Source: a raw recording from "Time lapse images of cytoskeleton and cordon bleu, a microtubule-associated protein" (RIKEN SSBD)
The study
The authors ask how microtubules affect condensate formation and actin assembly by the actin nucleator Cobl (cordon-bleu) at epithelial junctions. They combine recordings of cells with assays on purified proteins.

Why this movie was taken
It is a cell-free TIRF assay of actin polymerization, one of three recordings listed for this condition. Others use actin alone or actin with Cobl, for comparison. Actin monomers (1 µM rabbit skeletal muscle actin, 20% Alexa Fluor 488-labelled, grey) were mixed into polymerization buffer with 100 nM purified FLAG-tagged full-length mouse Cobl and 8 µM taxol-stabilized microtubules. Only actin is imaged; Cobl and microtubules are present but not visible. The buffer has 0.5% methylcellulose, and inactivated (NEM) myosin on the glass tethers filaments. Room temperature. Single panel, 82 µm field, 0.16 µm per pixel; 91 frames, 10 s apart, 0 to 15 min. Time 0 is the first frame; the delay since mixing is unknown. TIRF shows only a thin layer near the glass. Images are lightly smoothed, with one fixed contrast and no bleach or drift correction; brightness cannot be compared between movies.

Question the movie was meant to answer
How do actin filaments form, grow and become arranged over time when Cobl and microtubules are both present, and does this differ from the other conditions?

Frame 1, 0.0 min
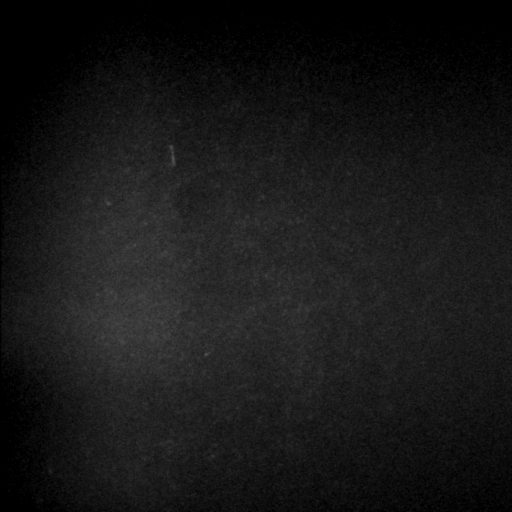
This is a purified system for watching actin assemble. Monomers must first come together as a dimer or trimer, which falls apart easily, so spontaneous nucleation is slow. Once a nucleus survives, its barbed end adds subunits quickly, at roughly 1.5 µm per minute for 1 µM actin in other work. Cobl carries three WH2 domains that bind actin monomers and are thought to gather them into a nucleus, bypassing the slow step. Taxol holds the microtubules polymerized, so they can act as a scaffold that may concentrate Cobl or change its activity. The experiment asks whether this combination alters how many filaments form, how fast they lengthen and whether they stay single or gather into bundles. Methylcellulose holds filaments near the glass and favours bundling by crowding, so bundles alone would not prove crosslinking by Cobl or microtubules.

At this moment the actin is still almost entirely monomeric, giving a diffuse haze whose unevenness probably reflects illumination. One filament about 3 µm long is clear, with a few short specks that could be young filaments or small aggregates. At the usual rate that filament would need about two minutes of growth, so nucleation probably began before recording. Neither Cobl nor microtubules can be located here.

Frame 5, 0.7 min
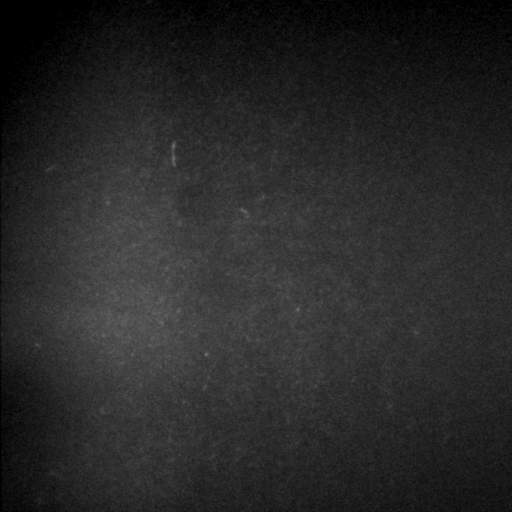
Elongation now runs ahead of nucleation. The first filament has lengthened from about 3.3 to 4 µm in 40 seconds while one end stayed nearly still, so subunits are probably adding mainly at the other, barbed end. That is roughly 1 µm per minute, with a large error over so short a time, and close to what free barbed ends do at this actin concentration. It gives no sign that Cobl or microtubules are strongly speeding or blocking growth. The filament also bends slightly, so it is not held along its whole length.

A short filament of about 1.5 µm appears and shifts by micrometres between frames, if it is the same one, so it probably formed in solution and is only loosely held near the glass. Another faint one appears to its left. The bright speck that stays put has not elongated, which fits an aggregate or stalled seed better than a growing filament. The haze brightens broadly, but a change in focus or illumination could do this, so it does not measure polymerization.

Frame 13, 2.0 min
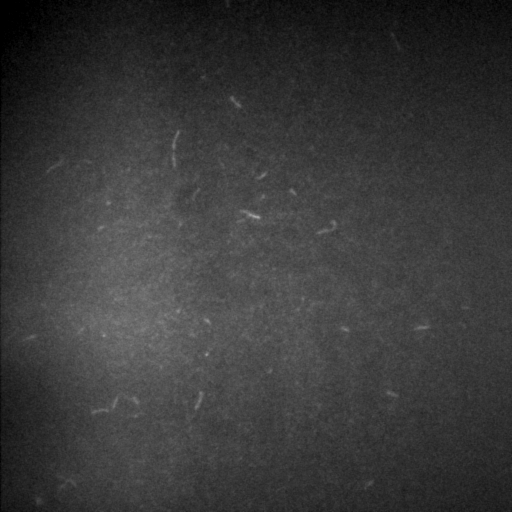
Many more filaments now contribute to polymerization: about twenty short ones are visible, against three or four before. They appear singly across the field, often first as specks that then lengthen, so nuclei are probably still forming, although some filaments may have grown in solution and only now reached the glass. The rise suits nucleation by Cobl: at this time the actin-alone recordings show fewer clear filaments, while those with Cobl but no microtubules show at least as many. Microtubules are therefore not needed for it, though the unknown mixing delay keeps this tentative.

The first filament has grown from about 4 to 6 µm at one end, roughly 1.6 µm per minute. This longer interval gives a better rate than the earlier estimate and lies near the rate usual for free barbed ends, but it is above the 1 µm per minute or so of filaments in this series' actin-alone recordings. The central filament has roughly doubled and now holds its place, probably tethered by myosin. Its brighter half may be an overlap with a second filament, but widespread bundling is absent. The persistent bright speck still has not elongated, supporting an aggregate.

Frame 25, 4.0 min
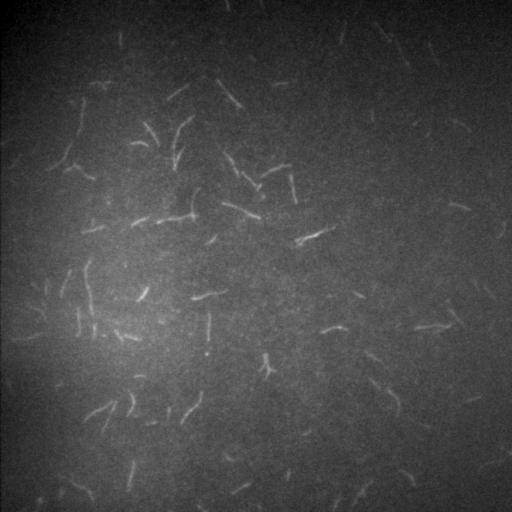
Filaments are still lengthening at an unchanged rate while their number at the surface climbs from about twenty to roughly seventy. The first filament grew from about 6 to 9.5 µm, and three others also gained about 3.5 µm, all near 1.7 µm per minute. Monomer is therefore not yet noticeably depleted. In this series, filaments with actin alone, or with Cobl but no microtubules, lengthen at only about 1 µm per minute. Growth is thus faster in the mixture containing microtubules, although a difference in buffer or free actin could do this as well as the microtubules themselves.

The count overstates new nucleation here: several filaments appear suddenly at 5 to 7 µm, far longer than 20 seconds of growth allows, so they formed in solution and then settled. Others start as short specks and may be newer. With Cobl alone the surface holds a similar number by this time and with actin alone fewer, so the number fits Cobl without requiring microtubules.

Filaments are also beginning to associate. A few are brighter with split ends, suggesting two or more lying side by side, and two close neighbours became a forked cluster with several ends. Arp2/3 is not listed, so this is probably side-to-side joining rather than branching. Crowding, Cobl or an unseen microtubule could cause it. Most filaments remain single. The bright speck still has not grown.

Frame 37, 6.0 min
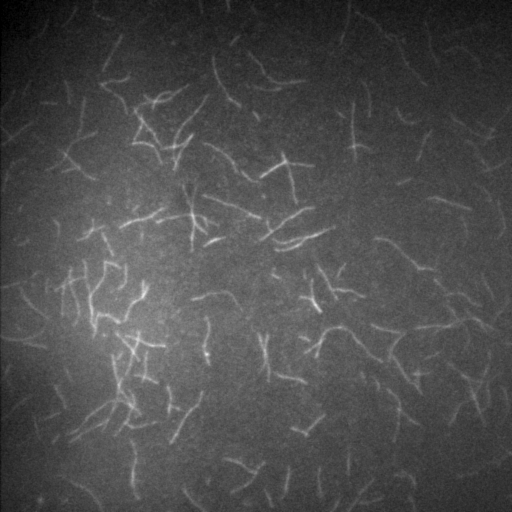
Polymerization continues at the same pace while the filaments grow into a loose, crossing network. Four well-isolated filaments each gained about 3.6 to 4 µm, mostly at one end, or roughly 1.8 to 2 µm per minute, so free monomer is not yet visibly limiting. More than a hundred filaments are now at the surface. Some arrived at 8 to 11 µm long, so landing from solution still inflates the apparent nucleation.

Side-to-side joining gains support: one arm of the forked cluster separated as an independent filament, leaving a pair whose ends splay at both sides. The central filament is now clearly two filaments sharing a segment. Their free ends both lengthened the same way, so they are probably parallel. These contacts are partial and can separate, which suits weak crowding-driven association, though Cobl or hidden microtubules could contribute.

A growing tip reached the persistent bright speck and continued past it, so the speck does not stop elongation.

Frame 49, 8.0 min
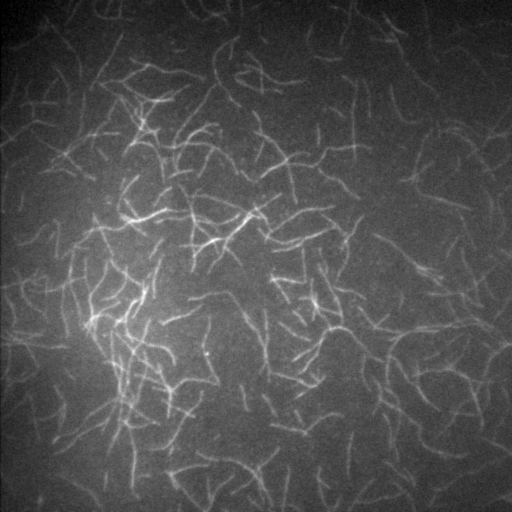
The filaments are now long and crowded enough to meet often, so arrangement changes faster than growth rate. Isolated filaments still gained about 3.5 µm, near 1.8 µm per minute, so monomer depletion remains undetectable.

Local bundles assemble in two ways. By landing: a filament roughly 14 µm long settled within 20 seconds across others near the centre, and within the next minute a bright stretch formed there, then extended while its ends stayed splayed. The brightness suggests several filaments side by side. By growth: the tip of the curved central filament reached the splayed pair, and the two now run together, apparently zippering along shared length.

These bundles bend and follow existing filaments rather than long straight tracks, which favours filament-to-filament association through crowding or Cobl over alignment on microtubules, though hidden microtubules could still take part. Most crossings remain simple overlaps. Surface density rose markedly, but continued landing means it cannot be read as nucleation alone.

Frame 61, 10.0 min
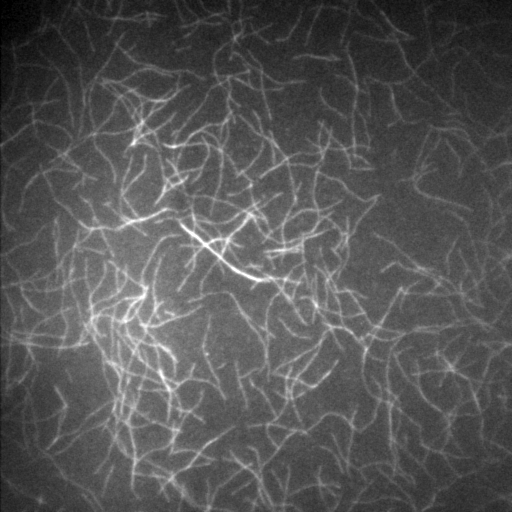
Bundling is now clearly happening in solution as well as at the glass. Between 9.3 and 9.7 min a bundle about 17 µm long, much brighter than any other, came down onto the surface, its upper end first and the rest within the next ten seconds. Elongation adds only about 0.6 µm in 20 seconds, so it must have assembled beyond the TIRF layer and then landed. It has since held its position, with finer filaments meeting its lower end.

Its brightness suggests many filaments packed together, and its smooth, gentle curve suggests a stiff structure. A hidden microtubule could form its core, but none is required: similarly bright bundles, one of them quite straight, also land within tens of seconds in recordings with Cobl alone and with actin alone. Crowding by methylcellulose, which bundles actin on its own above about 0.2% [PMC2443286], is therefore sufficient to explain it, although Cobl or microtubules may add to it. The older bright stretch beside it became dimmer and looser, so those contacts may be reversible.

Elsewhere, one fairly isolated filament gained roughly 3.5 µm, again near 1.8 µm per minute, so strong monomer depletion is still not evident. The network is denser, but most filaments remain single or simply cross. Several now radiate from one point at lower right, perhaps an overlap or landed cluster.

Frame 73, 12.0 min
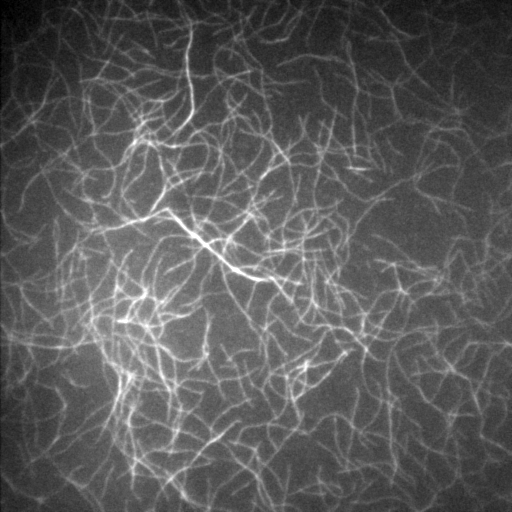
Bundles formed in solution keep joining the surface network, and those already there are becoming connected. A second bright bundle, about 13 µm long, appeared near the top within a single ten-second step at about 10.3 min, so it too landed rather than grew in place. About 3 µm more of its lower end became visible in the next ten seconds, too fast for elongation, so that end settled late. Between about 10.3 and 10.7 min the filament that had grown past the persistent speck also roughly doubled in brightness along its upper part, so another filament or small bundle probably landed alongside it.

The large central bundle now meets its left neighbour. Its upper end advanced about 2 to 3 µm, a distance ordinary growth could cover, although further settling or zippering could contribute. The sharp bend at this junction, like the new bundle's hooked lower end, is hard to reconcile with one stiff microtubule running through it, but a hidden microtubule could still occupy either straighter arm.

Smaller filaments also gather into brighter strands at lower left, yet most still cross singly. Crowding makes lone ends hard to follow, so I cannot say whether monomer depletion has begun slowing growth.

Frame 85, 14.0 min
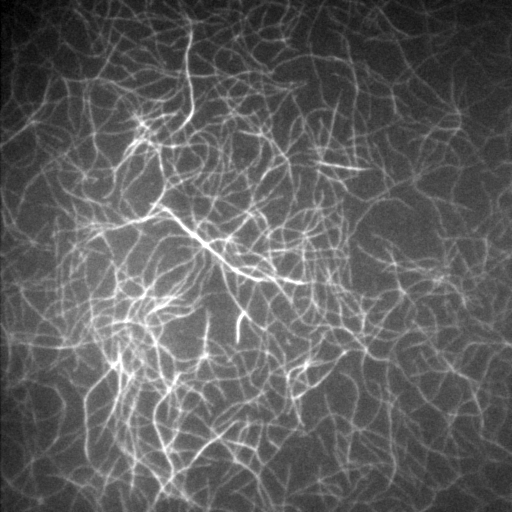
Landing and bundling now make the most conspicuous changes in the network, while total visible filament still rises by nearly a fifth over these two minutes, mostly through many smaller gains. In the lower left, two long strands, each about 17 µm, settled within tens of seconds near 13.0 and 13.5 min, each becoming visible from its upper end downward. Such lengths cannot be grown so quickly, so filaments or small bundles probably settled from solution. A short, very bright bundle about 5 µm long then landed just before 14.0 min, its bent end meeting an existing filament.

The large central bundle thickened along a fainter strand at its right end, so filaments there probably gathered side by side. Its left neighbour still splays into finer filaments, consistent with incomplete packing. The persistent speck has become a bright node where five or six filaments now cross or meet, perhaps only because the mesh around it is dense.

A straight bundle at upper right went from about 4 to 8 µm, but more than half of that came in one ten-second step, suggesting settling rather than growth. Its straightness would suit a hidden microtubule, yet a stiff actin bundle would look the same. Most filaments still cross singly, and crowding prevents a fair test of monomer depletion.

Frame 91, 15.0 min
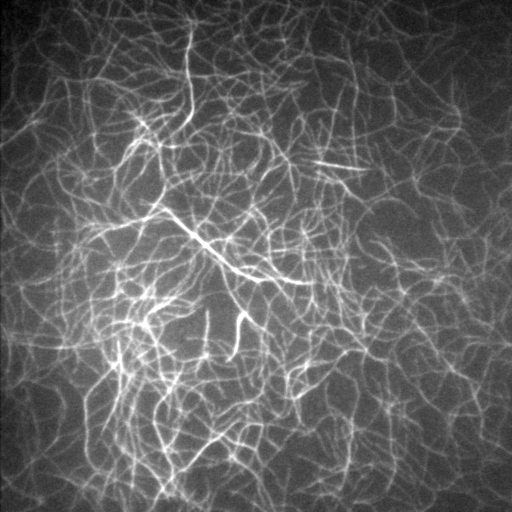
Filaments and bundles are still settling and packing together, within a network whose main architecture has now largely stabilized. The short bundle that landed just before 14.0 min went from about 5 to 8 µm. It gained roughly 1.5 µm in the first 10 seconds, about five times faster than free barbed ends grow, and had nearly stopped by 14.7 min. Its bent tail therefore probably sank into the TIRF layer after the rest had landed. A strand roughly 10 µm or longer also became more distinct at lower right, probably by settling or gathering of filaments.

The large central bundle gained only about 1 µm at its right end, compatible with elongation, while the straight upper-right bundle barely lengthened. At lower left, splayed filaments converge more tightly on a bright node, suggesting lateral packing.

By the end, a few bundles are embedded in a dense mesh of mostly single filaments. The mesh is denser than in the actin-alone recordings, as it is in the second recording with Cobl and microtubules. That fits more filaments, which Cobl alone can give, together with the faster elongation seen only when microtubules are present. Bright bundles also form with actin alone, so they are not specific to this mixture.

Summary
Actin monomers nucleate slowly, then elongate quickly, mainly at barbed ends. Cobl is thought to help nuclei form, and microtubules may act as a scaffold or change its activity. At 0 min most actin was still monomeric, with one clear filament. By 2 min about twenty short filaments were visible, by 4 min about seventy, and by 6 min more than a hundred. Those that could be followed lengthened at roughly 1.4 to 2 µm per minute until about 10 min, with no visible sign of monomer depletion. That is near published barbed-end rates but faster than the 1 µm per minute or so seen with actin alone in this series. Many filaments formed in solution and then settled, so surface counts overstate new nucleation. From 4 min neighbours began joining side to side, and by 8 min local bundles formed by landing and zippering. From 9.3 min bright bundles arrived nearly full length, joined the network and thickened. By 15 min a few bundles lay within a dense mesh of mostly single filaments, its main architecture largely stable.

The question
This movie, set beside the others, answers the question partly. Filaments appear singly across the field (2 min), lengthen steadily, overlap and begin to bundle (8 min), and end as a mesh containing a few bright bundles (12 and 15 min). Number: by 4 min about seventy filaments are present here and in a second recording with Cobl and microtubules, about sixty to eighty in two with Cobl alone, and about twenty to forty in two with actin alone. This fits nucleation by Cobl, with no clear addition from microtubules. Elongation: measured the same way, filaments grow at about 1.3 to 1.6 µm per minute with Cobl and microtubules, 0.7 to 1.1 with Cobl alone and 0.8 to 1.0 with actin alone. Growth is thus about one and a half times faster with microtubules. Bundling: bright bundles also land with Cobl alone and with actin alone, so neither protein is required. With two recordings per condition, unknown mixing times and no microtubules-without-Cobl control, the cause of the faster growth stays open: microtubules, their buffer or taxol, or a difference in free actin.

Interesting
1. Bright bundles landed nearly full length at 9.3–9.7 min and near 10.3 min. Assembly away from the glass is fairly certain. A bundle about 15 µm long landed in the same way with actin alone, so methylcellulose crowding suffices; whether Cobl or microtubules add to it is unknown. Lowering methylcellulose in each mixture would tell.

2. Bundles took different shapes: the central bundle meets its neighbour at a sharp bend (12 min), whereas the upper-right bundle is strikingly straight (15 min). Straight bundles might contain a microtubule and bent ones might be actin only, or separate bundles meeting end to end. This is a guess, as a straight bright bundle also landed with Cobl but no microtubules. Two-colour TIRF would test it.

3. One bright speck stayed in place without elongating, a growing tip passed it by 6 min, and by 13 to 14 min it was a bright node where five or six filaments crossed or met, only slightly more than the dense mesh around it. It is probably an aggregate or stalled seed; an actin-containing Cobl condensate that gathers filaments is possible but speculative. Labelled Cobl, photobleaching recovery and a Cobl-free control would distinguish these.

